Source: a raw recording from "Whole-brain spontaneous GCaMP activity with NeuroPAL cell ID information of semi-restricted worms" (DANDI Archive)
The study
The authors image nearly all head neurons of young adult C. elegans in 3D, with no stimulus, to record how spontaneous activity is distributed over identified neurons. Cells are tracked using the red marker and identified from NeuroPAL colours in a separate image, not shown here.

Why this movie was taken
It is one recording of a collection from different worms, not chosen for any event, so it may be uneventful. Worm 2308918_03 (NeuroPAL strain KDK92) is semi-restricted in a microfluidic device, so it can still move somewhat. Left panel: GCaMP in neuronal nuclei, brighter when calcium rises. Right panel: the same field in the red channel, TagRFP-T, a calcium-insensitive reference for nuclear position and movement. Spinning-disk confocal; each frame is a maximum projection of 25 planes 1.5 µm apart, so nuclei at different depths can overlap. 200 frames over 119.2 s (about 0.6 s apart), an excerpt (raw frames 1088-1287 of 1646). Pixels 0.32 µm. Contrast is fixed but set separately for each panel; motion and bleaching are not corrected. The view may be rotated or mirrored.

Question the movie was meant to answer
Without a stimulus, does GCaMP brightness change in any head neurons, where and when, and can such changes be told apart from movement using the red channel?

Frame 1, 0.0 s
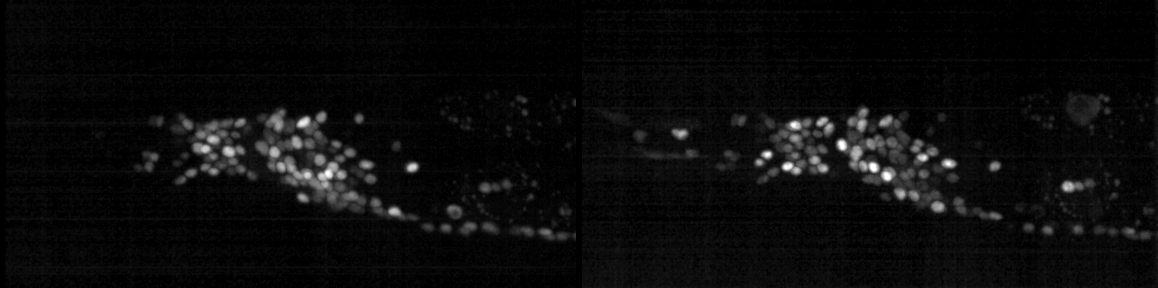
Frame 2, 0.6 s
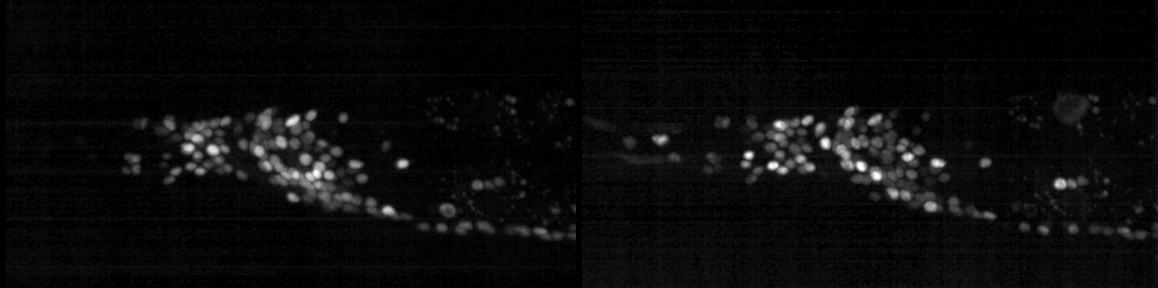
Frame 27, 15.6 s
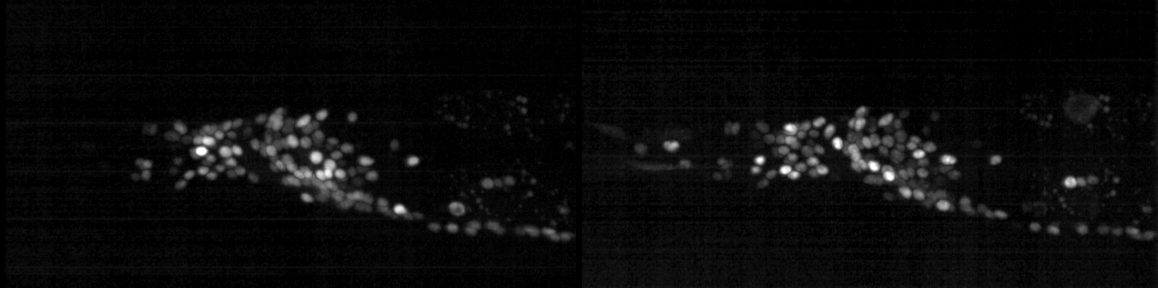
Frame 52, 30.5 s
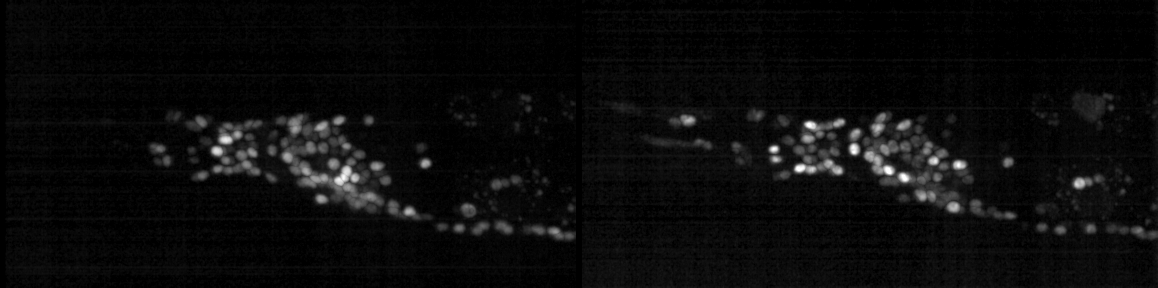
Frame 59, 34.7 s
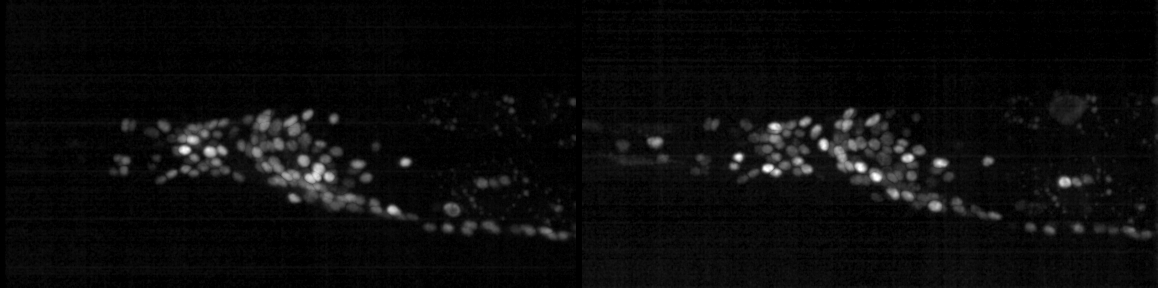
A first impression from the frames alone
Two opposing calcium patterns alternate without a stimulus, and the first appears to return. Frames and notes: the dorsal, rear-edge and posterior ventral nuclei are relatively bright in the first 10 s, then fade while the large neuron and the ventral group gain. From about 60-70 s the order reverses: the first set rises two- to threefold, the ventral group loses its lead, and most of the set stays high to 119.2 s. The dorsal nucleus becomes brighter after 78 s than it was at the start. TagRFP-T shows no matching changes, and the head reverses several times within each pattern. Established knowledge: other whole-brain recordings show opposing command states. Inference: this may be an A-B-A alternation of circuit states. It is unusual because no lasting body reversal accompanies it.

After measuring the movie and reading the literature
One opposing brain switch, not a proven cycle
With no stimulus, about 9 of 82 measured spots in a worm's head brightened 1.5- to 2.9-fold around one minute while 10 dimmed to about half; this single switch resembles a known kind of brain-state change, but the claimed return to an earlier pattern did not hold up.

The tests that the claim of alternation needs came out against it in this clip. Sets defined on the second half did not clearly oppose each other in the first (p 0.10-0.22), sets defined on the first half had no opposing partner, there is only one crossing, and linear detrending removes the opposing set. Tests of identity and behaviour could not be run: NeuroPAL labels, the body wave and the other 1446 raw frames are not available here.

What is seen is one coordinated switch. Between 50-59 s and 78-95 s, 9 of 82 ROIs (about one per nucleus) rose more than 1.5-fold, most of them 2.2- to 2.9-fold, and 10 of 82 fell below two thirds; no ROI changed that much in red (0.89-1.16). The risers include the dorsal nucleus, the rear edge of the ring gap and posterior ventral nuclei; the fallers include the large neuron, one ventral ROI and the far posterior nucleus. The first set was moderately bright at the start, fell by about 25 s and rose again. The second set did not mirror this: the large neuron was already bright and dipped near 30 s, some cells were already declining, and two ventral ROIs barely changed.

Could data handling make this? A maximum projection can mix overlapping nuclei, and the 119 s excerpt of a longer recording makes one step look like opposing trends; the excerpt is the more serious limit. Registration, focus or bleaching cannot easily make nine ROIs rise with flat red.

In other worms the strict test found opposing sets in 3 of 5 clips; 2 of 5 passed held-out tests both ways, one of these with only 1-3 opposing ROIs; 1 of 5 (16020019) showed clear repeated alternation. I withdraw the earlier 5 of 5, whose selection favoured opposition. The same pipeline run on red found no opposing ROIs in 6 of 6 movies, and it detects alternation in 16020019, so it is not blind.

The best explanation, inferred at about 70%, is a switch of the known forward/reversal command activity. The nearest opened papers describe anticorrelated, bistable AVA and RME clusters (PMC13661047) and negatively correlated forward and reverse sets without movement (PMC7014571). A missing body reversal is therefore expected under restraint, not unusual. Coincident independent drifts remain possible (about 20%). Cause, identity and any link to behaviour are untested. The record is unpublished, so this clip is unreported, but its biology is known; what is left is one plateau of about 40 s in one partly moving worm.

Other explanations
(1) Separate slow changes that coincide (independent cells, drift): about 20%. For: detrending removes the opposing set, two B ROIs decline well before the switch, held-out test fails. Against: 9 ROIs rise 1.5-2.9x together; phase-null p 0.005.
(2) Arousal, imaging-light or other brain-state change that is not a forward/reversal command: about 7%; no test possible here.
(3) Motion, focus, overlap or registration as the whole cause: about 3%. Against: red 0.89-1.16 in all 82 ROIs. Individual ventral ROIs can be mixed by overlap.
(4) Bleaching: contributes at most about 9% globally, 33.7 to 30.8, and cannot make cells rise.
(5) Separate question, true A-B-A in this clip: about 15%.

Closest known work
PMC13661047 (opened at passages): nearest. AVA and RME clusters anticorrelated, bistable and prolonged; buffer-only sessions shown by caption (Fig 1 supplement 1d). Same: long opposing states. Differs: tetramisole, flow switches, named cells.
PMC7014571 (opened at passages): forward-active neurons negatively correlated with reverse-active ones in immobilised worms, so no body reversal is needed. Differs: immobilised, cells identified.
PMC8439659 (opened at passages): immobilisation alters the correlation structure, and RIM dynamics seem slower. Differs: crawling then paralysed.
PMC12768384 (opened at passages): anticorrelated forward and reversal clusters; mean dwell 0.2-0.33 min, shorter than this clip's plateau of about 40 s.
PMC8009680 (opened at passages): tracking method only.
Kato et al. 2015 was searched for by title and not reached.
Left as new: at most one long plateau in a partly moving worm, n = 1.

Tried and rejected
A check: first registration gave no output; a lighter version worked (main correlations 0.93-1.0). Registration was weaker elsewhere (lowest 0.81 in 16020021). A check: PC1 on raw log GCaMP contaminated by edge ROIs. A check: 5 of 5 movies opposing, 3 recurrent; withdrawn, because median removal and sign selection favour opposition and r(P,N) near -0.9 is partly built in. A check replaced it: ROIs at least 7 px apart, no median removal, phase-randomised null, detrending, split halves, and the same selection on red, which gave 0 opposing ROIs in 6 of 6 movies. Red did give one-sided groups of 1-4 (up to 7 at the lower threshold), so one-sided groups are not evidence by themselves.
Against: split-half tests fail in this clip and in 16020021 both ways, and in 16020023 one way; 16020018 has no opposing set over the whole clip; detrending reduces main to 1/0, 16020023 to 2/1 and 16020021 to 6/1.
Position coupling: |r| 0.35 or less for A ROIs, but ROI 6 reached -0.60; in other movies PC1 correlated with head x up to 0.70 (16020023) and 0.54 (16020021), so movement coupling is not excluded there.

